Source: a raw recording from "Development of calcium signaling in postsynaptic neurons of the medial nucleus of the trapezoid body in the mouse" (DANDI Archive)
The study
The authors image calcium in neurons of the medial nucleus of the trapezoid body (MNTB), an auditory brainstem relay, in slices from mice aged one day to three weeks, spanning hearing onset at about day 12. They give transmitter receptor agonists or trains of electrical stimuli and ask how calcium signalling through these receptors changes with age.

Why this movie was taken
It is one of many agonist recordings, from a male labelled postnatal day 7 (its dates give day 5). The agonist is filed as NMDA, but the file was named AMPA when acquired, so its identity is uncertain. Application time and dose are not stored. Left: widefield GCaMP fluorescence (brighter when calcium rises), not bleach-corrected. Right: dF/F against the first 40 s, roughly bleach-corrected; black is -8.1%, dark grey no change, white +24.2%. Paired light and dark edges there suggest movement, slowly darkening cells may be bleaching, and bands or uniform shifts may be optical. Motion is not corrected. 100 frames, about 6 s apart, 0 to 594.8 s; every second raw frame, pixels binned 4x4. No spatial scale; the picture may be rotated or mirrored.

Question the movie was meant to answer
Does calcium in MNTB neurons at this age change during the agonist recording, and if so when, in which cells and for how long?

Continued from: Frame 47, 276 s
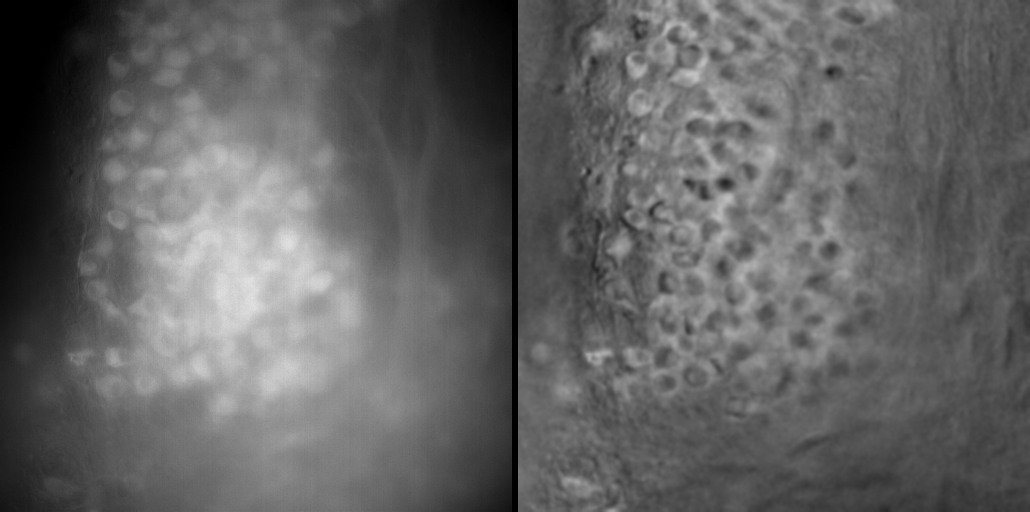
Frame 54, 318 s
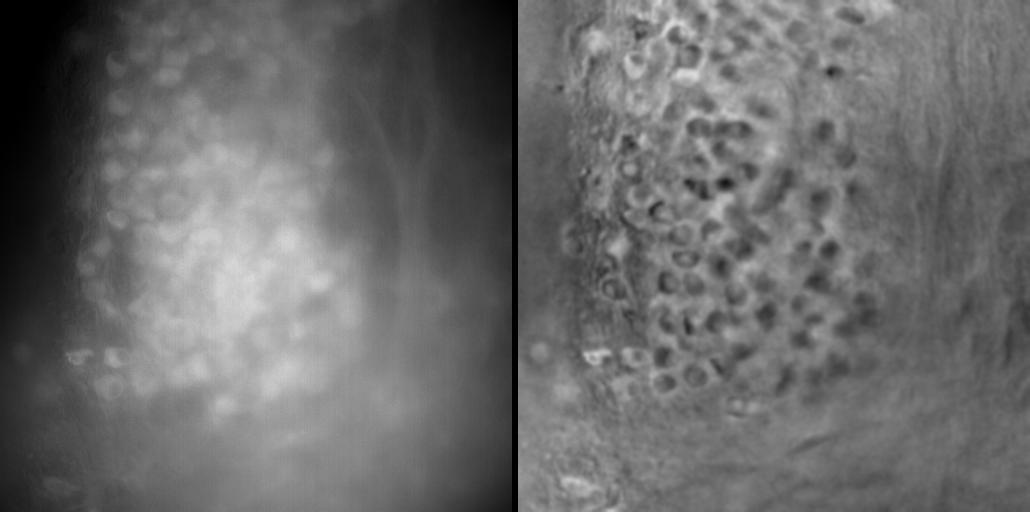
Recovery continues slowly, and the MNTB neurons that held their signal longest are now joining it. Over these 42 s, a near-side principal neuron in the upper nucleus loses its bright ring step by step, while a few cells just above it stay pale, so calcium may still be raised in those. Somata along the lower near side and the far flank darken gradually against tissue that stays light. The upper nucleus brightens and dims as a whole between frames, which is optical and not a second response.

Slow clearance after agonist washout probably contributes to the fading rings, with neuropil or deeper cells recovering later. It cannot explain the continued darkening of somata that seemed near rest by 246 s. In raw fluorescence many somata are now visibly blurred, so loss of focus probably accounts for much of it, with bleaching, acidification or swelling possible besides. An elongated structure that darkens beside the mid-nucleus is bright in the raw image at the start and brightened with the other MNTB cells, so it is probably a row of blurred neurons losing signal and not a vessel.

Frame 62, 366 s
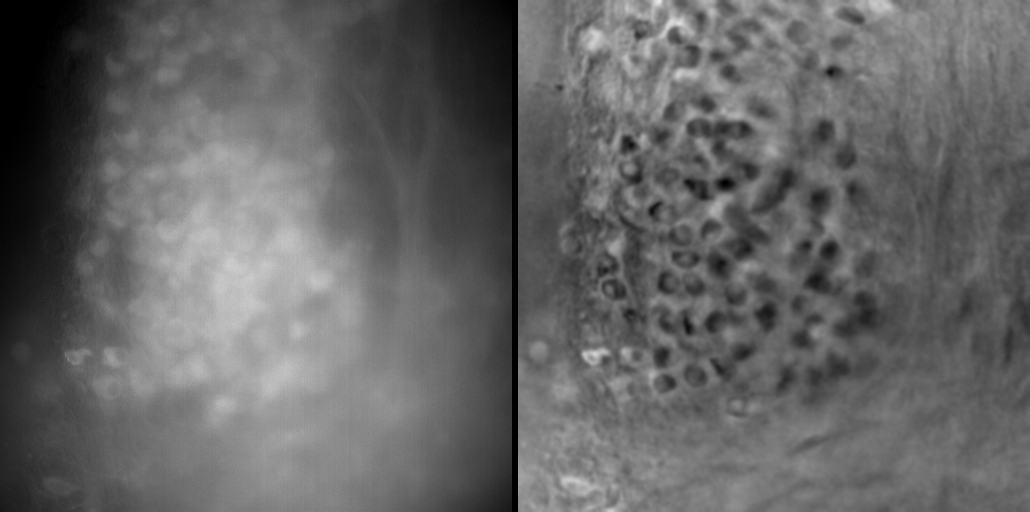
The MNTB shows no second response: over these 48 s no soma brightens as a whole, and the darkening is slow and shared by lower, middle and far-flank cells. Some of the last pale somata near the upper near side also lose contrast, and the haze between cells keeps falling toward its starting level, so most of the agonist-evoked calcium has probably been cleared, though a few pale cells remain.

Several near-side neurons now appear as dark rings around a lighter centre, the reverse of the pale rings seen during the response. At the start these cells were bright rims around a dim nucleus, so the loss follows the cytoplasm, where most of the GCaMP seems to lie. Defocus would produce exactly this, by spreading rim light into the nucleus and the gaps, and raw somata are now blurred throughout the cluster, so it is the likeliest main cause. Bleaching, acidification or a real fall in calcium would also darken the rim, but would not blur the cells. Tissue between somata stays lighter, as expected if it receives their blurred light.

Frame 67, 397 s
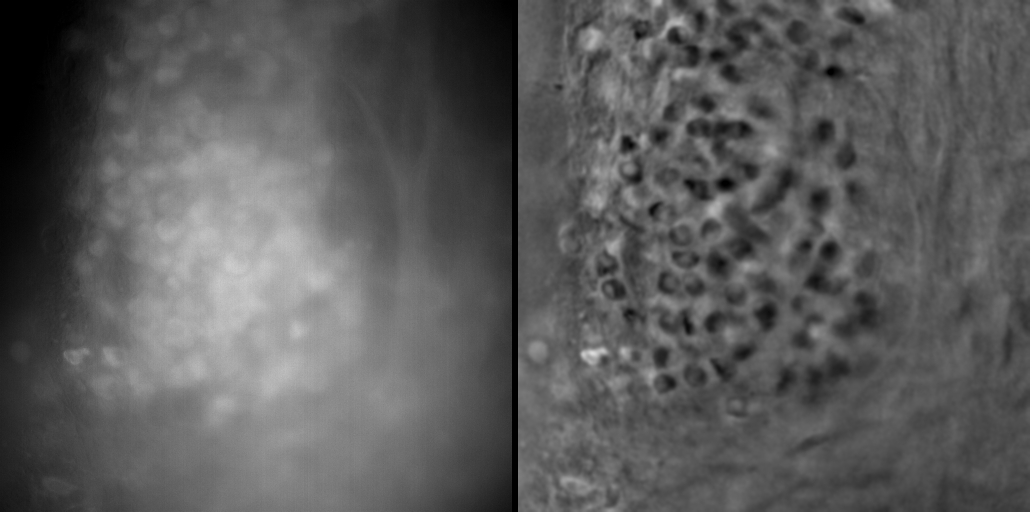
The MNTB neurons have largely settled, with no new calcium response. Over these 31 s their dark somata and rings keep nearly the same contrast against the tissue between them, deepening only slightly. The drop between 379 and 385 s dims the upper and lower ends of the field, cells and cell-poor tissue together, while mid-nucleus neurons hardly change, so it is optical and not a further fall in calcium. Most agonist-evoked influx has probably ended. The darkening has slowed since 366 s, which weakens steady bleaching as its only cause, although 31 s is short, the bleach correction is approximate, and blurred cells report their calcium poorly.

A few cells do not follow this pattern. Small, sharply outlined bodies at the lower near-side edge stay above their starting signal, as do some pale cells near the upper near side. The edge bodies were blurred at the start and are sharp now, so movement into focus probably explains them. They also brightened with the response, whereas injured, GCaMP-filled neurons in neonatal cortical slices took no part in evoked activity (PMC11232372), so damage is less likely. Nothing suggests ongoing calcium oscillations, at least at this slow sampling.

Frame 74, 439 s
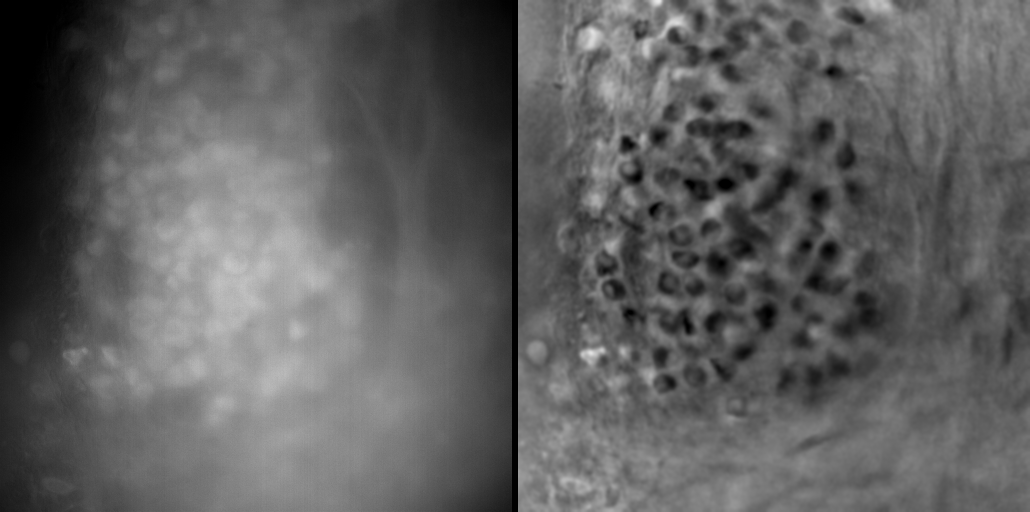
The MNTB neurons stay settled, with no second calcium response: across 42 s no soma brightens as a whole, and the dark somata and rings hold nearly the same contrast with their neighbours. Calcium entry and extrusion are therefore probably in balance, as far as blurred cells can show. With little further loss since 366 s, constant bleaching explains the darkening less well; a focus shift that has slowed fits better, and a lasting change in the cells such as swelling remains possible.

Tissue above and below the nucleus, including the ends of the strand-rich side, lightens by about 5% between 409 and 421 s and largely stays lighter. This lift is smooth and banded, contains no emerging soma-sized patches, reaches almost cell-free tissue and spares the middle of the field, so it is optical. The surround's rise at 156 s was different: it reached 8 to 10% in the middle of the strand side, where these bands have no effect, which strengthens the reading of active cells there. Of the bodies at the lower near-side edge, the outermost stays bright while its neighbour slowly fades, as expected if focus is still changing.

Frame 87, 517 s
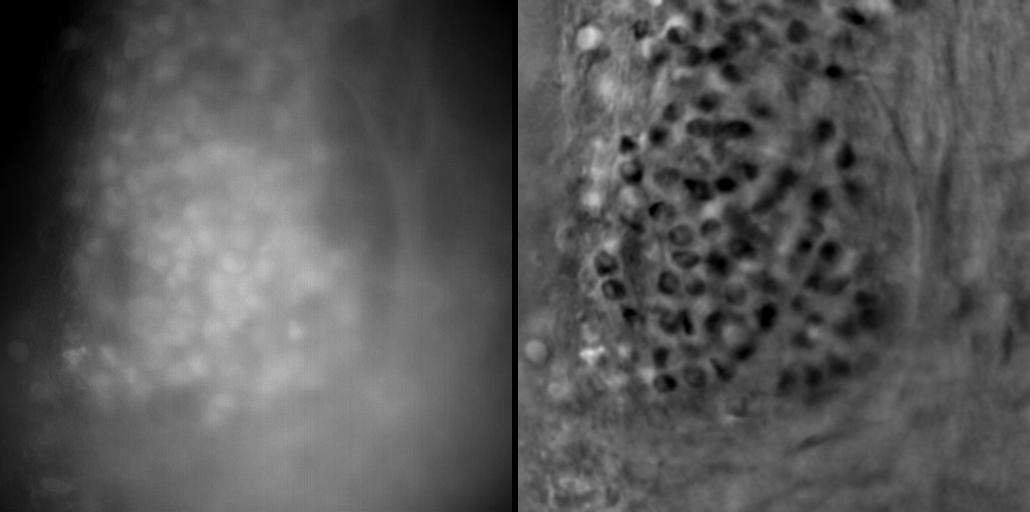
The MNTB neurons remain settled: over these 78 s no soma brightens as a whole, and the dark somata, dark rings with lighter centres and paler tissue between them keep nearly the same pattern. Calcium entry and extrusion are probably balanced, with no sign of a second agonist response. The image rate could still miss brief spikes.

The tissue above and below the nucleus, which lightened between 409 and 421 s, now dims and lightens again in step with cell-poor regions, and ends darker at 517 s without any soma-sized patch fading separately. That reversal supports the optical reading of the earlier lift.

The somatic darkening has deepened only slightly since 366 s. That course fits a focus shift that slowed down, perhaps with lasting swelling, better than steady bleaching alone, although the bleach correction is too approximate to exclude some. Raw somata remain blurred while a few deeper bodies sharpen, so the tissue is probably still creeping through focus. At the lower near-side edge the outermost bright body persists while its neighbour keeps fading, so these are not oscillating; focus explains them more easily than damage.

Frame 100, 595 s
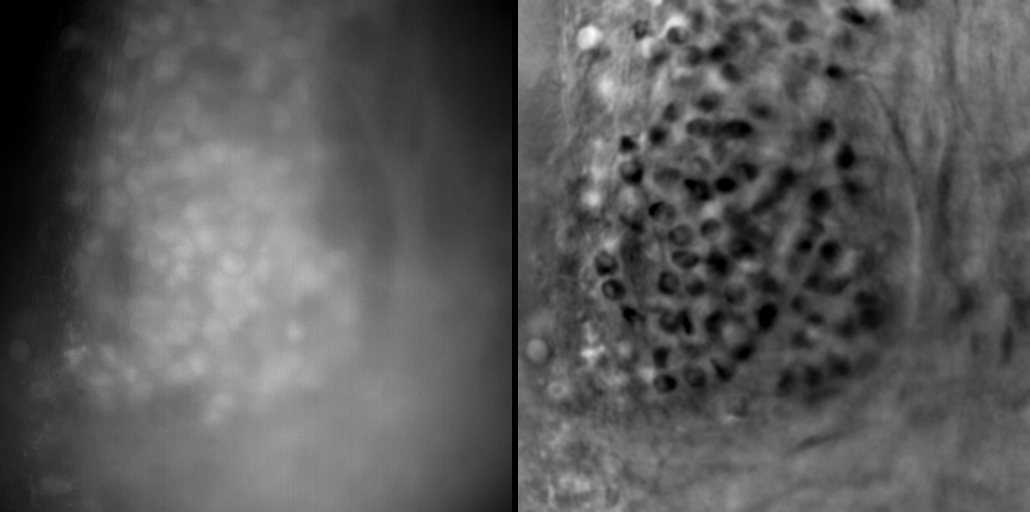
The MNTB neurons end the recording settled, with no second calcium response: over these 78 s the same somata stay dark, the same rings keep lighter centres, and no cell brightens as a whole. Only broad shading shared with cell-poor tissue shifts. Calcium entry and extrusion are probably balanced, though brief spikes could be missed. The outermost bright body at the lower near side stays well above its starting signal and its neighbour continues a slow fade, so neither shows a slow oscillation.

The movie therefore supports one slow, staggered response: tissue around the nucleus from about 150 s, lower principal neurons from about 162 to 168 s, upper ones by about 174 to 186 s, and a peak in the nucleus at about 192 to 204 s. Measured at half height it lasted roughly 60 to 95 s; lower neurons rose about 15 s earlier, but durations overlap between lower and upper cells. Agonist spread and washout probably explain the order, but nothing here separates NMDA from AMPA.

The final darkness cannot be read as calcium below rest: the somata are out of focus, and the approximate bleach correction could hide some continued loss.

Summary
MNTB principal neurons relay calyx of Held input as inhibition. Applied agonist can act on them without the calyx: NMDA receptors would admit calcium directly, AMPA receptors mainly through depolarization and voltage-gated channels. Before 144 s the neurons showed no clear calcium rise, while the tissue slowly deformed. Surrounding tissue brightened from about 150 s and peaked near 168 to 174 s. Lower principal neurons followed from 162 to 168 s and upper ones by about 174 to 186 s, often as pale rings, consistent with cytoplasmic GCaMP. The nucleus peaked at about 192 s in its lower part and 198 to 204 s in its upper part, then declined everywhere. Agonist spread and washout probably explain this order, with pumps and exchangers clearing calcium.

The later darkness is probably mostly loss of focus. From about 246 s raw somata blur, first in the middle and far nucleus, and dF/F comes to resemble a negative of the sharp baseline cells. Bleaching and perhaps swelling may add to it. No second response appeared by 595 s.

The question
Partly. Calcium very probably rises in many MNTB neurons: 0 s shows no somatic response, 168 s shows pale whole somata in the lower nucleus, and 210 s shows them higher up while the surround has faded. Soma signal rose by roughly 8 to 18%, but most of this was shared with the tissue between cells, and focused somata exceeded it by only a few percent, so the true cellular rise is uncertain. At half height the rise lasted roughly 60 to 95 s, with overlapping values in lower and upper cells; loss of focus from about 246 s could have shortened the apparent decline. Cells that looked unresponsive in the mid-nucleus had already left focus before the response, so they cannot be called non-responders. Brief spikes could be missed, and without application time, latency is unknown. Nothing separates NMDA from AMPA, or shows change with age.

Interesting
Tissue around the MNTB brightened before its principal neurons (150 to 168 s). Other neurons, glia or neuropil might be more sensitive, or meet agonist first. Confidence is fairly high that cells are involved, because the rise reached tissue the optical bands spare and contained soma-sized patches; a second recording from the same animal also shows the surround brightening early, with cell-shaped bodies. Reversing bath flow, adding a tracer dye and using cell-specific GCaMP would test the cause.

Recruitment crossed the nucleus in about 15 s, lower neurons before upper ones. Drug arrival is the simplest explanation, but receptor number, magnesium block or excitability could vary along the nucleus during maturation. Confidence in the order is moderate, in any cause low. Local agonist puffs with motion-corrected confocal imaging and patch recording would help; low magnesium and selective blockers would separate the receptors.

Focus loss persisted after the response, and bodies along the near-side edge that were blurred at the start became sharp. Agonist-driven swelling is possible: among six agonist recordings in this dataset, those with larger rises in their cells tended to lose more cell contrast. Six is too few to be sure, bleaching also lowers contrast, and here movement began before the response, so slice drift is equally plausible. Vehicle controls and volumetric imaging with a reference fluorophore would test it.

